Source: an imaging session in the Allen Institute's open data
# A motor cortex neuron that fired when the water came begins to fire in time to fetch it

A thirsty mouse was given control of a water spout through one neuron in its motor cortex. The more the neuron fired, the faster the spout approached. But this neuron fired at the wrong moment. It stayed quiet while the mouse waited, and burst as the spout arrived, when a burst could hardly help.

About ten minutes later the same cell was bursting with the spout only halfway in, and pulling it the rest of the way. Its bursts had first grown stronger, and then come earlier. A movement of the mouse had also come earlier, and so had dozens of other neurons. In between came a collapse in which the cell seemed to have stopped working. The simplest reading is that the mouse learned to start an existing action sooner, and that the neuron came along as part of that action.

## The circuit and the experiment

Layer 2/3 of motor cortex is a sheet of excitatory pyramidal cells that receive sensory and thalamic input, excite one another, recruit local inhibition and drive the output layers below. A brain–computer interface makes one of these cells, the conditioned neuron, the sole cause of reward. The animal is not told which cell it is, and must find some way to make it fire.

The mouse was a four-month-old female in her fourteenth session. Her excitatory neurons carried the calcium indicator GCaMP6s, which brightens when a cell fires. A virus supplied the light-gated channel ChRmine, so that chosen cells could also be fired with a laser. The field was about 830 µm wide and lay 105 µm deep, at the top of layer 2/3 of primary motor cortex. It yielded 323 clearly active cells. Activity is given as the percentage rise above resting fluorescence. A "burst" is a rise of more than 70%.

Each trial began with a tone. The spout then had ten seconds to travel 13 steps to the mouth. Its speed followed the conditioned neuron about 0.3 s later, more closely than it followed anything else in the field (correlation 0.85). The mouse earned water on 100 of 117 trials in 19 minutes. Rest and laser stimulation came both before and after.

The gain, meaning spout speed for a given brightness, changed at least three times, judging from the spout's motion. Trials 1–20 were easy and typically took under two seconds. Trials 21–45 had a medium gain. Trials 46–78 were hard, with a gain about a third lower. From trial 79 the gain returned close to medium. The two medium stretches, called early (21–45) and late (79–114) below, therefore show the circuit under nearly the same rule before and after practice, although thirst and alertness may also have changed.

## 1. The neuron belonged to the act of getting the water

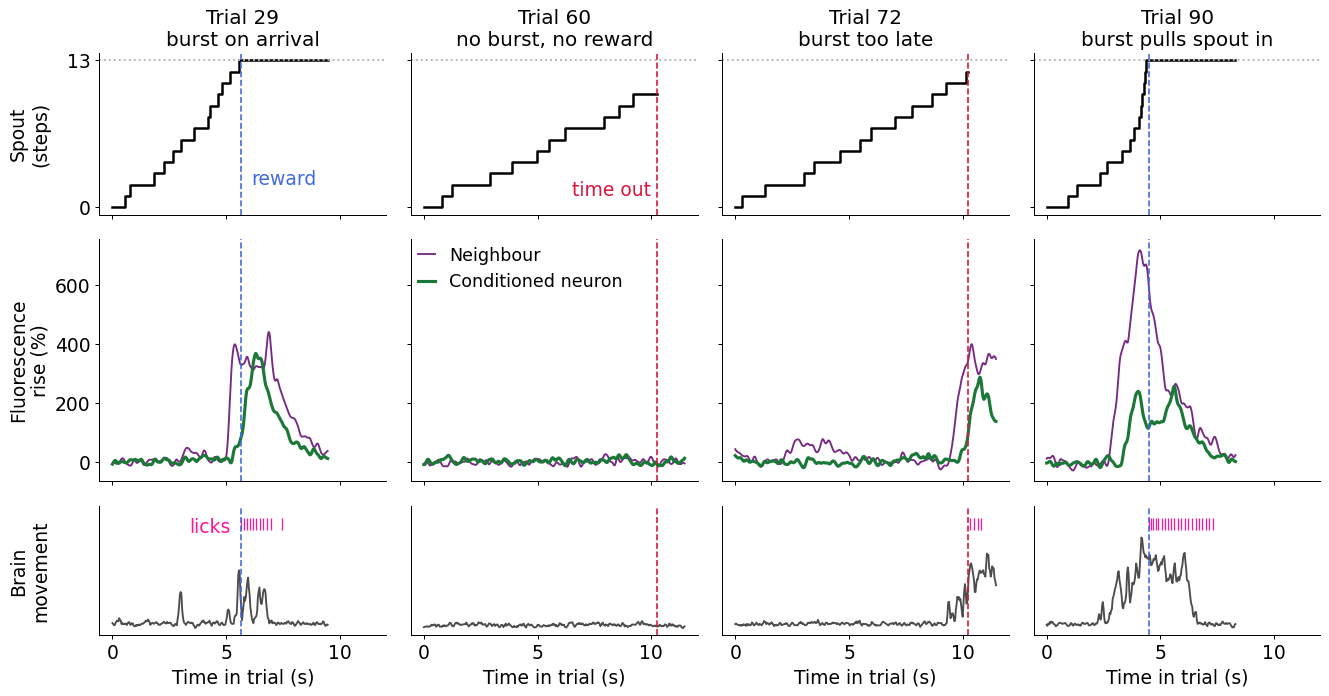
The conditioned neuron was nearly silent outside the task. It gave seven small bursts in seven minutes of rest, the largest reaching 155%. During the task it gave 96, with a median peak near 270%. The start tone did not excite it. Its average signal peaked about half a second after the water came.

Such a cell could earn rewards at first only because the spout also crept forward between bursts, driven by the resting glow of the cell and the tissue around it. In early trials the creep ran at about two steps per second, and only 11% of the steps fell within bursts. Trial 29 in the figure is an example: the cell fires only as the spout arrives.

Water itself was not needed. On three failed trials the spout stalled just short of the goal, and the cell burst at or just after the deadline, by 130–290%, with no reward. Trial 72 is one of them.

Bursts came when the spout was near. Over trials 21–78, the cell began one burst in 141 seconds spent with the spout in its first three steps. It began 13 in the 18 seconds spent with the spout at step 11 or beyond. Nearness and waiting time go together, and on the rewarded trials of this period they predicted bursts equally well. The easy trials favour nearness: there too the burst began at a median of step 11, but only 1.4 s after the tone, against 5.6 s in early trials.

In the published version of this task, mice can feel the spout's approach with their whiskers (Daie and colleagues, 2026, preprint). The likely chain is that the mouse senses the spout coming, gets ready to drink, and in doing so fires the cell.

## 2. The burst first grew, then moved from the end of the approach to the middle

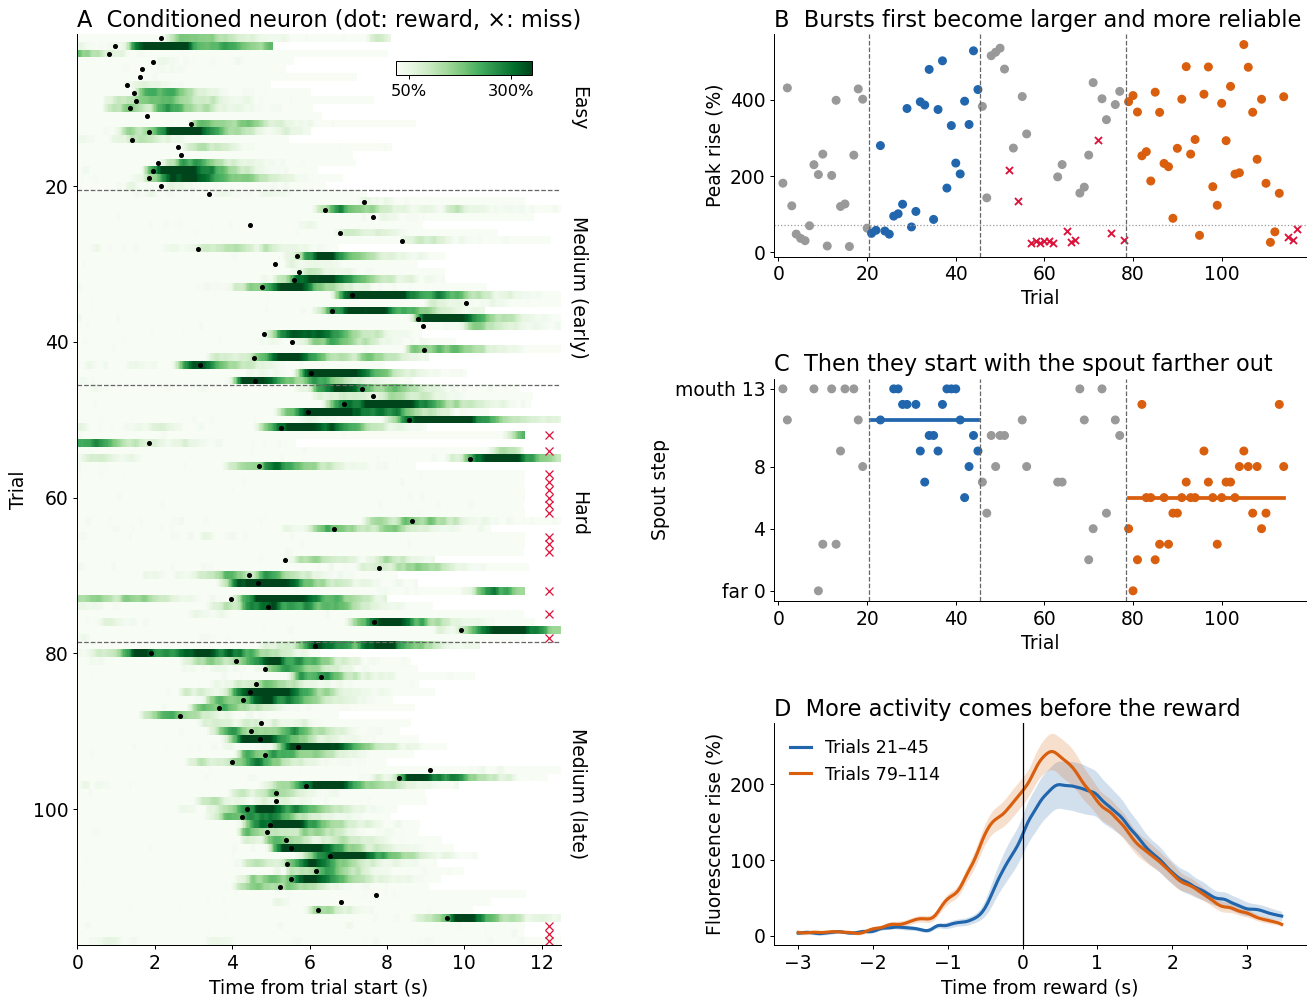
The first change was in strength. The cell burst on only 13 of the 20 easy trials, and its median peak per trial was about 150%. Across trials 21–45 the peak climbed steeply (rank correlation 0.68), with no reliable change yet in when the burst began. The cell then burst on every successful hard trial, with a median peak of 377%, and on 33 of the 36 late trials. Late bursts were no taller than early ones (median 284% against 326%).

The second change was in timing. In early trials the burst began with the spout at a median of step 11 of 13. In late trials it began at step 6 (20 and 33 trials with bursts, p < 0.0001). It also came sooner by the clock, 4.1 s after the tone instead of 5.6 s (p = 0.002). Its lead over the reward grew from 0.4 to 0.9 s, and mean activity in the last second before reward rose from 49% to 115%. Bursts now covered 46% of the spout's steps. Trial 90 in the first figure shows the result: a slow creep, then a sudden pull.

The practical benefit was modest. Median time to reward went from 5.7 to 5.1 s, which is not a reliable difference (p = 0.11). However, the creep had meanwhile slowed to 1.6 steps per second, and alone would have needed about eight seconds. The earlier burst made up that loss. The slowing itself accounts for only about one step of the five-step shift.

The advance partly wore off. Bursts began around step 4 or 5 in the first twelve late trials, but around step 8 in the last twelve (trend p = 0.01). Nor did the cell adopt the best strategy, which is to fire at the tone. In late trials elapsed time predicted its bursts at least as well as position did, so the mouse may have been using either.

A plausible mechanism is that each slightly premature burst was followed within a second by water, and that this reinforced starting from farther out. A passing surge of effort after the failures on hard trials may also have contributed.

## 3. The mouse moved when the neuron fired

No record of body posture was available, but the brain itself shifted by several micrometres around each reward, and settled as licking stopped. This displacement is an indirect sign of when the animal was moving.

Of the 96 task bursts, 85 (89%) began within half a second of such a movement, against 32% for random moments, in part because both clustered around reward. The movement also changed with practice as the neuron did. It began at spout step 11 in early trials and at step 6 in late ones, and its lead over reward grew from 0.5 to 1.3 s. Across trials, the spout positions at which movement and burst began were correlated at 0.67.

The bursts were not an optical effect of the movement. They decayed slowly, like the calcium signals evoked in the same cell by the laser. Three movements during rest came with rises of at most 31%. The link was also not absolute. The seven small bursts at rest came with no detectable movement, and on 15 rewarded trials the mouse drank without any burst.

So control of this neuron was probably not a purely mental act. The cell appears to take part in a real movement, perhaps of the jaw, tongue or forelimbs, which the mouse came to make sooner. The recording cannot say which body part moved, or whether the cell helped command the movement or reported it.

## 4. When the task got harder, cell and mouse fell still together

The hard stretch exposed the weakness of waiting for the spout. To arrive in time the spout must average 1.3 steps per second, and the creep now averaged 1.2. The mouse succeeded six more times, with some of the cell's largest bursts, and then began to fail. She missed 14 of the 33 hard trials, including six in a row over 69 seconds.

On 11 of those 14 misses the conditioned neuron did not burst at all, and on 10 of the 11 there was at most a brief twitch. Trial 60 in the first figure shows this stillness. The experimenter noted that the neuron had "crashed" and that the threshold had to be put back.

The cell had not been damaged or lost from view. Its resting brightness at the start of these misses matched that in the successful late trials. It resumed bursting while the task was still hard, and the mouse won 8 of the last 11 hard trials. With the gain restored she won 36 in a row.

One possible mechanism is a loop that stalls. The cell waits for the spout, while the spout waits for the cell. Yet on six silent misses the spout reached step 10 or 11, which had usually been close enough. The surrounding tissue was also about 7% dimmer during the wait than on successful hard trials, which suggests that the mouse had partly disengaged. At the same gain, the spout crept at 0.9 steps per second on silent misses and 1.6 on successes, so a quieter cortex may itself have slowed it.

The last three trials of the session were silent misses too, at medium gain. They followed a fall in licking from about 17 licks per trial to between 6 and 10, and look more like satiety.

## 5. The neuron was a late member of a sequence, and the sequence moved earlier

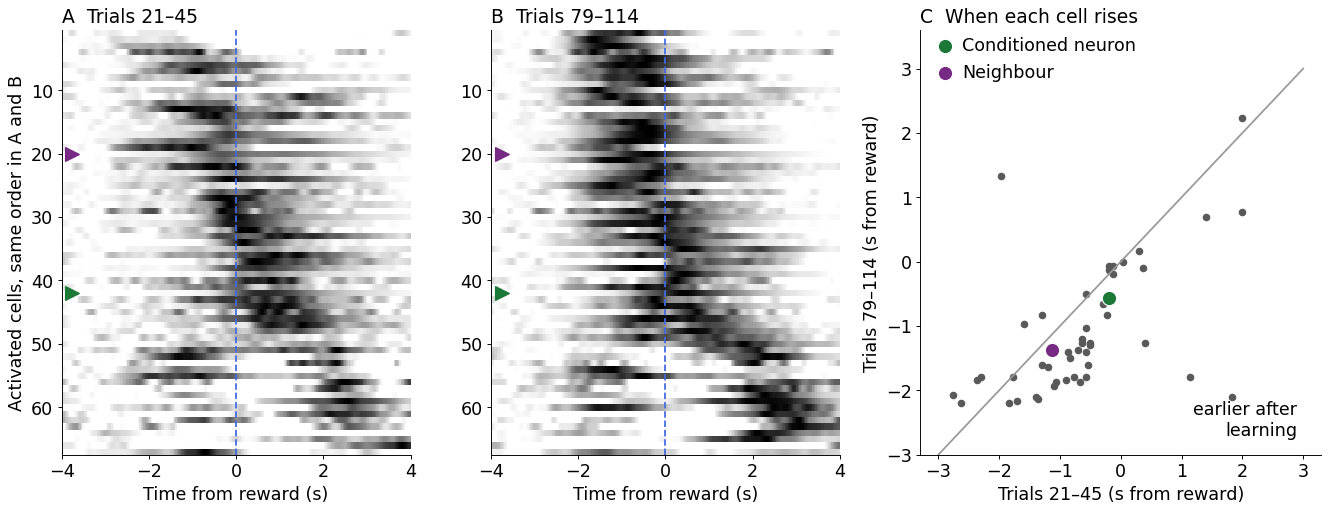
About a quarter of the cells, 79 of 323, changed their activity around reward by more than both chance and the fluctuations of the surrounding tissue. Of these, 67 were activated and 12 suppressed. The activated cells took turns: 39 peaked before the water, 13 in the next 1.5 s, and 15 later still, around the end of drinking. The conditioned neuron came late in this order, with 43 of the 67 rising before it.

Activity also preceded the act itself. Thirty-six cells were already above baseline 0.2–0.8 s before the brain detectably moved. The start tone, in contrast, was followed by mostly small responses in fewer than 5% of cells. This patch of cortex was concerned with the coming action more than with the signal that a trial had begun.

Most cells took little part. Eighty-eight (27%) showed no sign of any relation to reward, and about half had signals too small to separate from the background. Only four cells swung by more than 100% on average, and the conditioned neuron was the second strongest. The other three lay within 125 µm of it, although weaker task cells were spread across the field.

Cells largely kept their roles. Their early and late time courses had a median correlation of 0.76, and their order was broadly preserved (rank correlation 0.62). But of 48 cells clearly activated in both stretches, 36 rose earlier relative to reward in late trials. The median advance was 0.47 s, more than in any of 1,000 shuffles of the trials. The conditioned neuron's advance on the same measure, 0.37 s, was ordinary.

Timed from the conditioned neuron's burst instead, the other cells had not reliably shifted. The sequence thus seems to have moved largely as one piece, starting with the spout farther out. It did lag the movement by 0.4 s more than before, but the brain's resting position had drifted, making movements detectable sooner.

Large gains were rare. In the last second before reward only 15 cells clearly gained activity and three lost it, and the conditioned neuron had the second largest gain. Daie and colleagues likewise found that large changes were confined to a few cells, the conditioned neuron among them.

## 6. A neighbour outperformed the conditioned neuron but could not fire it alone

The largest task signal belonged to a cell 29 µm from the conditioned neuron. This neighbour was almost silent on the first three trials and reached about 850% by the eleventh. It also had the largest gain from early to late trials: its activity in the second before reward grew by 149 percentage points, against 63 for the conditioned neuron on the same baseline. Most of that was a recovery, since it had been nearly as active in trials 11–20.

It also fired first. It led the conditioned neuron on 59 of 68 trials, by a median of 0.6 s. From timing alone it looks like the cell that sets the conditioned neuron off.

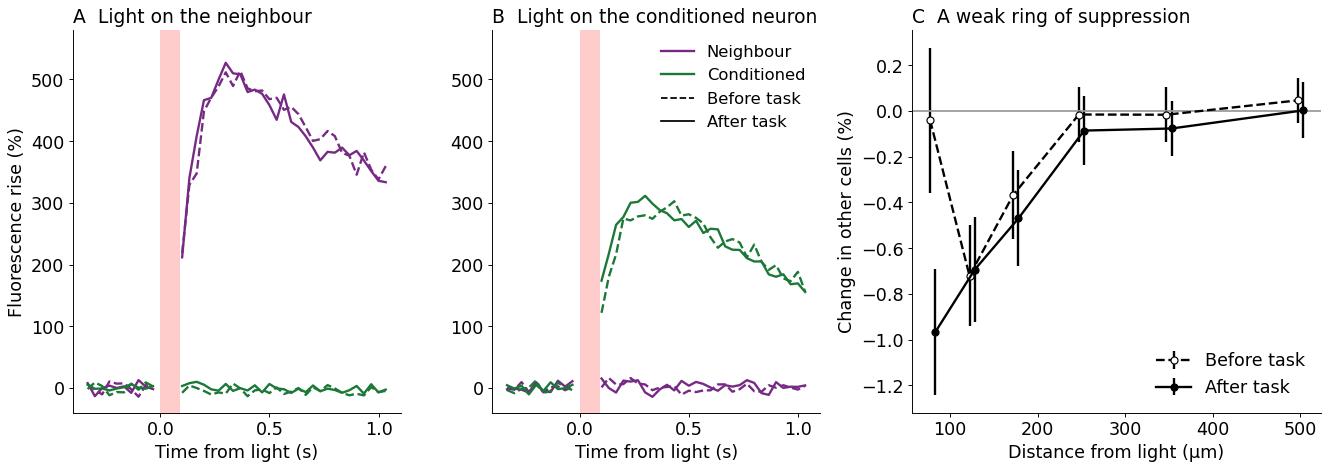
The laser gave that idea no support. Driving the neighbour to about 460% changed the conditioned neuron by −2 ± 2% (mean and standard error), with no response either before or after the task. Driving the conditioned neuron to about 270% changed the neighbour by 2 ± 3%. A second laser spot on the conditioned neuron did excite the neighbour, but it lay only 23 µm away, within reach of the light itself.

The two cells were correlated at 0.40 during the task, but only at about 0.1 or less in the rest periods before and after. They probably share an input that is switched on by the action. A weak synapse between them could have been missed, since the test used brief pulses outside the task and calcium reveals only firing.

## 7. The local circuit answered with weak suppression, and showed little trace of learning

The laser visited 50 sites about 20 times each before the task, and again afterwards. A pulse typically fired three nearby cells, and 96% of the active cells within 20 µm responded. The responders included 69 cells with no clear task signal, so their silence in the task was not a failure of the indicator.

Excitation hardly spread beyond 60 µm. At 100–150 µm, cells were instead dimmed by 0.7 ± 0.15%, an effect seen around 38 of the 50 sites and gone by about 250 µm (panel C above). A similar excitatory centre and suppressive surround is known from auditory and parietal cortex (Khoury, Ferrone and Runyan, 2025). It most likely arises because pyramidal cells recruit inhibitory interneurons, which were not visible here.

This ring was the same before and after the task. Closer in, at 60–100 µm, a suppression of about 1% appeared only afterwards (p < 0.05). That is one of several distances compared, and directly lit cells also responded 19% more strongly after the task, so it is weak evidence of plasticity.

The conditioned neuron itself had not become easier to fire with light. Its response changed by −9% at one spot and +3% at the other. None of the other 48 sites detectably excited it, before or after. Nor did the cells active around the action become clearly more correlated at rest: their mean correlation stayed below 0.1.

Daie and colleagues, stimulating groups of ten cells across days and mice, did find changes in local connectivity, and argue that these support the learning. This session does not contradict them. It sampled few of the possible inputs, and single connections were mostly too weak to measure.

## What this session suggests

In this one mouse, a cell tied to the arrival of the spout came to fire more reliably, and then early enough to hasten that arrival. It advanced together with a movement and a sequence of other cells, and without a measurable rise in its response to light.

Work on monkey interfaces suggests that fast learning mostly reuses existing patterns of activity (Golub and colleagues, 2018), and this session fits that view. My guess is that what changed here was the trigger for an existing drinking action, perhaps in frontal cortex, thalamus or basal ganglia. If so, hiding the spout's approach from the mouse should delay or abolish the burst, and moving the spout in by hand should bring it on.

